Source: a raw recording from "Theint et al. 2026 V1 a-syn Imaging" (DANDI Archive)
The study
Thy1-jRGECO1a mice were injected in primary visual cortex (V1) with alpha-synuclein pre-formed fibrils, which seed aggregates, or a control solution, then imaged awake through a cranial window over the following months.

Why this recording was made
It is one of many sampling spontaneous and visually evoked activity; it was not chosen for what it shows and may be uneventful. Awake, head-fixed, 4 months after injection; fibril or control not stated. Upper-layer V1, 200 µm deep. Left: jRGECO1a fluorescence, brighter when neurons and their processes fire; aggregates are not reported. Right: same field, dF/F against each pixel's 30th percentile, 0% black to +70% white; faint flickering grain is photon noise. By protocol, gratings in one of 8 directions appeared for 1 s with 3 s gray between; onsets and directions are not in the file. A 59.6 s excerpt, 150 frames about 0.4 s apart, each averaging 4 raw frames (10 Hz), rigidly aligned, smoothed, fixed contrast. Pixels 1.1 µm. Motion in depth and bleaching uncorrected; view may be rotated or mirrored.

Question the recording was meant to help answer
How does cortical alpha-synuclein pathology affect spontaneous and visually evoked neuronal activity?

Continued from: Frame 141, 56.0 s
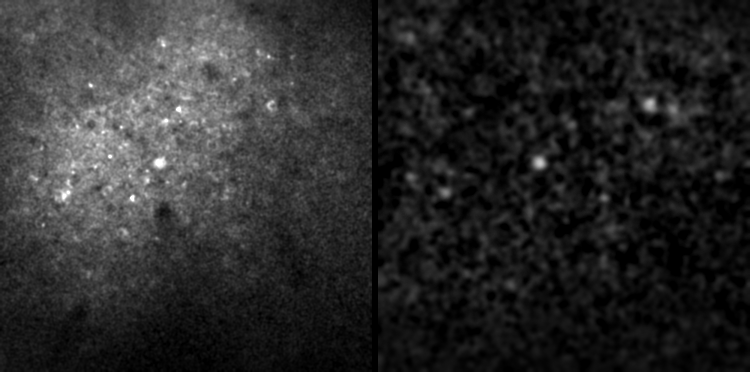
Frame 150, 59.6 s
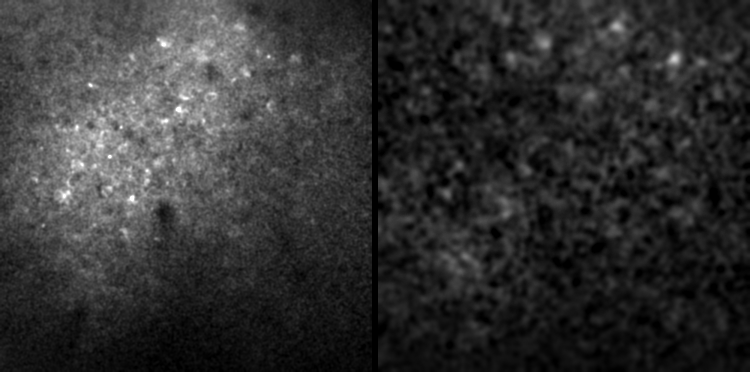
Layer 2/3 passes through a quiet gap with one or two brief bursts, and then the fifteenth neuropil response begins. The central soma from 56.0 s loses most of its dF/F by 56.4 s and the rest by 56.8 s while its body stays visible, which supports a brief burst followed by calcium clearance. Another soma, farther from the vessel and probably the elongated cell seen at 20.0 and 25.6 s, is weak at 57.2 s, absent at 57.6 s, raised at 58.0 s and strong at 58.4 s against nearly dark neuropil, favouring selective firing. It is back near background by 59.2 s. A soma near the upper margin flashes at 58.0 s only.

Neuropil then rises across the field at 59.2–59.6 s, and the lower-margin soma that tends to mark onsets lights up again at 59.2 s. One upper-margin soma persists and strengthens, a better firing candidate than its fading neighbour.

This rise completes an unbroken series, one every 4 s from 3.2 s onward, so grating drive is the likeliest cause. The broad events at 13.2 and 25.2 s fall midway between rises and need another source. Movement timed to the stimulus could share the rhythm, and without onset records this remains an inference. The excerpt cannot reveal any effect of alpha-synuclein.

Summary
Layer 2/3 pyramidal neurons of V1 load calcium when they spike and clear it quickly, within a frame or two in Thy1-jRGECO1a mice (PMC6181368). The dominant event is a field-wide neuropil response that recurs every 4 s without a miss, fifteen times from 3.2 to 59.2 s. Each jumps within one frame, lasts about 1.2 s and ends abruptly, as 1 s gratings every 4 s should drive. Its size varies from about 3% to 15% dF/F in the labelled cluster.

Somatic firing was sparse around it. Some cells fired with the responses, others in the gaps, and the central soma above the presumed vessel burst in both, for example at 14–16, 19.2–20 and 27.6 s. Broad co-activations came at 13.2, 25.2 and 51.2 s. Inert bright structures kept their brightness through most of this, dimming clearly only near 50.8–51.6 s, so depth motion was mostly small.

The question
This movie does not answer how alpha-synuclein pathology affects activity. The treatment group is unstated, aggregates are unlabelled, and there is no matched control. It does suggest that this cortex still responded reliably to gratings four months after injection while keeping selective firing in single cells. The rhythm was absent in two black-screen recordings of the same mouse. The rise scaled with local sensor fluorescence and inert structures did not brighten, which argues against screen light. Stimulus-linked movement cannot be fully excluded, and among three grating recordings from other mice only one showed a comparable, weaker rhythm. Tuning cannot be measured without stimulus records, and normal, raised or reduced activity cannot be distinguished. Nine months after striatal seeding, somatosensory cortex showed raised and more synchronous activity (PMC8643497), but that needs group comparison.

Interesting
1. Two broad co-activations, at 13.2 and 25.2 s, began 2 s after a neuropil response, about 1 s after a grating should have ended. Arousal, running or a delayed response could cause this. Confidence is low with two events. Pupil, running and onset times would test it.

2. Cells seem to divide by phase. One group (upper-edge, ring-shaped and flank somata; 4.4–5.2, 25.2–26.4, 38–39 and 45.6–46 s) was never strongly active during the 1.2 s responses, whereas a few cells, including a lower-margin soma bright in 13 of 15 onset frames, were active almost only then. Stimulus suppression and stimulus drive would explain this. Confidence is moderate, because the groups were chosen after inspection and a small stimulus-linked focal shift could mimic it. Longer volumetric recordings with stimulus labels could decide.

3. Several small bright structures persist from 0 to 59.6 s with little dF/F. They may be lysosomal sensor accumulation, known for jRGECO1a (PMC4846379, PMC6181368), or lipofuscin. Persistence is fairly certain, identity is a guess. Spectral imaging, then LAMP1 and phospho-synuclein staining in fibril and control mice, would identify them.

